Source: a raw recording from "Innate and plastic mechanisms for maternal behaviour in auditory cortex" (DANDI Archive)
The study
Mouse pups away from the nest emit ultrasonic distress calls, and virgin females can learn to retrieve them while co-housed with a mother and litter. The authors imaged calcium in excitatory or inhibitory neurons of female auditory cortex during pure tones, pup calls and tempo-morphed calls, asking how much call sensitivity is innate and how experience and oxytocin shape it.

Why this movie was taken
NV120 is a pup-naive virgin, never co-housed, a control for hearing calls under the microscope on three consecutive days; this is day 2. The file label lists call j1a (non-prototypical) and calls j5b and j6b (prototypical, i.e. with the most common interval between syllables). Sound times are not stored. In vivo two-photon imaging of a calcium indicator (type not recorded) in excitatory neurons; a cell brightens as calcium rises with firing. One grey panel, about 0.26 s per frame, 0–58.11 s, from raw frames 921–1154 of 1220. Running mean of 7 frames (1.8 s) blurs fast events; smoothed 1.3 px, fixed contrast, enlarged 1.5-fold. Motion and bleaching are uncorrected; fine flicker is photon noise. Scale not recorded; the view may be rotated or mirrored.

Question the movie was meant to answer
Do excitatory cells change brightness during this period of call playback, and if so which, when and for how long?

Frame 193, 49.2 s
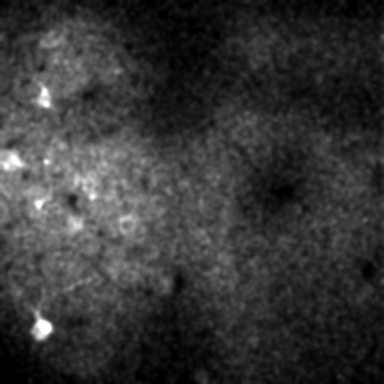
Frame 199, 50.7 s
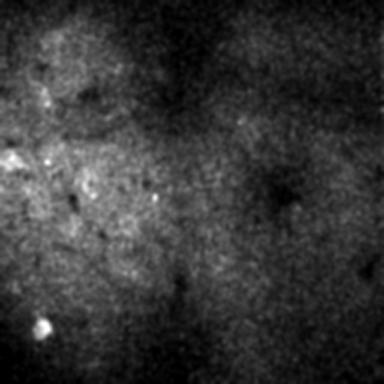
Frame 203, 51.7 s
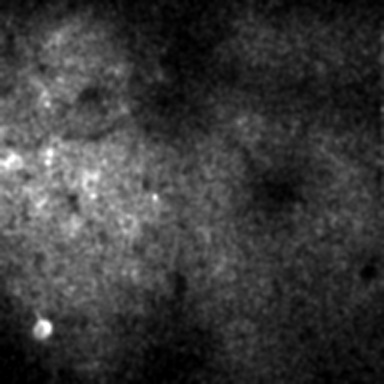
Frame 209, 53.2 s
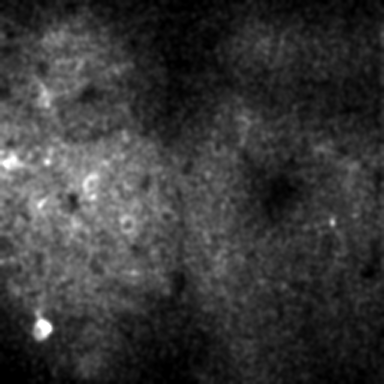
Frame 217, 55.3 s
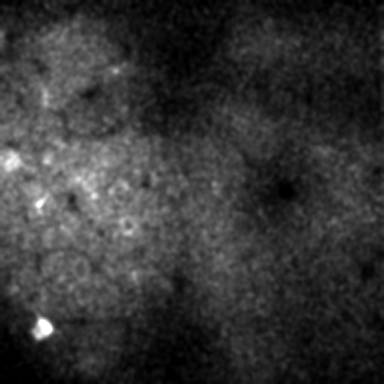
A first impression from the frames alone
Two sets of structures appear to alternate between 49 and 58 s, suggesting a small axial shift or opposed activity. Seen: near 49 s and at 53-55 s the edge soma is angular with a dendrite stub and the spot across the gap is bright; at 53-55 s the first ring is small and crisp with a dark core. At about 50.7-51.7 s and 56.3-57.1 s the edge soma is rounder and dimmer, the spot across the gap is diffuse or gone, the first ring is broad or incomplete, and the compact spot beyond the second ring appears in the same place both times. The far-tissue spot shows only in the 53-55 s state. Known: a depth shift can swap small processes without moving the pattern sideways. Inference: the dip near 51 s and the fall after 55 s may be partly axial motion, contrary to the reading that the ring varied only by noise. Opposed firing of two groups is the less likely alternative. The lobe neuron fits imperfectly, being dim at 54.8-55.3 s.

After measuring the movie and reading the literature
Brain cell parts flash in turn, cause uncertain
In the last ten seconds of this mouse recording a tiny spot lights up twice just as an edge cell and another spot dim, but no matching back-and-forth change of focus could be detected, so separate calcium flashes that happened to interleave are the likeliest account.

No z-stack, sound times, movement record or raw frames exist here, so true depth and any link to calls are untestable. What follows uses one movie, two cycles and a coarse focus proxy.

In a pup-naive virgin's auditory cortex a compact spot flares at 51.2 s and again near 57.3 s, after 49 quiet seconds. The edge neuron, its dendrite stub and an elongated spot dip in 2 of 2 cycles. Within frames 189-228 the compact spot opposes the gap spot (r -0.84) and the edge soma (-0.81).

They do not switch as one. The stub fades at 54.1 s, the gap spot at 55.9 s, the lobe neuron at 52.8 s, and the far spot appears in only 1 of 2 bright periods. One ring has higher core contrast in both bright periods, as claimed; the other does not, and diameters do not alternate. The soma's change of shape is partly display clipping.

A back-and-forth focus change should alter inactive tissue too. On an axis built from two sister recordings, with rings and puncta masked, bright and dim periods differ by 0.017 against a null spread of 0.091 (p 0.78). The start-up movement does register, and the antiphase survives removal of this proxy; an injected change is also detected. An alternation under about 0.18 of the sister difference would be missed.

Against my reading, focus probably was not constant. The proxy falls between the two dim periods, and both rings follow it in this window (r -0.76 and +0.72), though hardly earlier. A slow drift may have altered the rings; a small or local tilt may also have touched the spots.

Opposed firing is not established either. Circular shifts reproduce the antiphase in about 2% of tries, before correcting for a window chosen after viewing. It is absent in 0 of 3 showing it, that is, none of three testable windows, all in one sister movie; the other cannot test it. The compact spot has 7 events across three movies, with no fixed level of soma or gap spot at its peaks. The edge soma co-varies with gap spot and lobe neuron in 3 of 3 movies, but with its stub in 2 of 3.

Running averaging broadens events and rounds their edges; it could blur short gaps but not create two opposite flares, and deconvolved flares last about 8-11 raw frames. Choosing this excerpt could make chance timing look like a pattern.

My inference, about 75%, is ordinary calcium activity that interleaved by chance. The nearest opened paper, PMC7318612, already describes axial artefacts in small processes; co-active modules are also known. Nothing of general weight is left as new. The source paper could not be opened.

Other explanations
Axial motion contributing to the swap: about 14%. For: proxy drift and ring-proxy correlations of -0.76 and +0.72 in this window, and ring core contrast 130/102/161/95; thin processes are depth-sensitive. Against: proxy A-B difference 0.017, p 0.78; antiphase survives regressing out the proxy; compact spot versus proxy only -0.07; puncta do not alternate; staggered switching. Small or local tilts are not excluded.
Reproducible opposed activity: about 6%. For: r -0.84 and -0.81; shift chance about 2% uncorrected. Against: 0 of 3 testable sister windows; +0.40 between compact spot and soma over the whole main movie.
Different sounds driving the two sets: about 4%; untestable, no sound times.
Processing as the whole cause: about 1%. Lateral drift is small, and deconvolved compact-spot events span about 8-11 raw frames.

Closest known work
Nearest: PMC7318612 (opened, passages). Axial shifts of several microns in awake mouse cortex brighten and dim boutons while somata change little; z is measured against a reference volume. Same: the concern raised here. Differs: they have a z reference; here a coarse proxy shows no alternation. What is left as new: only this unrepeated 10-s interleaving, of no general weight.
PMC6968873 (opened, passages): auditory cortex cells form modules of correlated spontaneous activity. Same: co-active subgroups. Differs: many cells and days.
PMC5614559 (opened, passages): neighbouring thalamocortical boutons have heterogeneous tuning. Same: small neighbours act differently. Differs: thalamic axons, tones, anaesthesia.
PMC6974354 (not opened; abstract): soma and tuft coupled, fewer events away from the soma; relevant to the stub.

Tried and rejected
Correction: I had counted both sister movies as negatives; rec_15980741 has no window with both sets active, so only 3 overlapping windows in rec_15980739 test it. The first proxy kept the rings; repeated with rings and puncta masked, conclusion unchanged.
Background difference maps A1-B1 versus A2-B2: r 0.005, sliding null -0.02 +/- 0.03; same-state blocks 0.059 versus adjacent opposite blocks 0.105. No positive control for this map, and adjacency favours neighbours, so it is not relied on. Correlation with movie mean: 0.672/0.687/0.699/0.701, no alternation. Start-up axis: -0.072/-0.047/-0.083/-0.128. Axis to rec_15980741: 0.022/-0.118/-0.14/0.037; to rec_15980739: -0.597/-0.654/-0.762/-0.782; neither alternates. Half-field proxies: top -0.437/-0.257/-0.335/-0.565; bottom -0.506/-0.526/-0.56/-0.694, the bottom lower in each B than the A before it, with B1 only 0.02 lower. Other puncta: (134,272) 75/107/145/113; (116,71) 104/114/119/212; dark spot (145,184) contrast 89/121/129/100, none alternating; dark spot (180,283) 61/70/51/45, none.
Automatic antiphase pairs (r <= -0.66): 0/30, 2/88, 0/42, 4/154, 0/64, 6/1399 in main, 741, 739, 689, 658, 856; it missed the known main pair, so its zeros do not count.

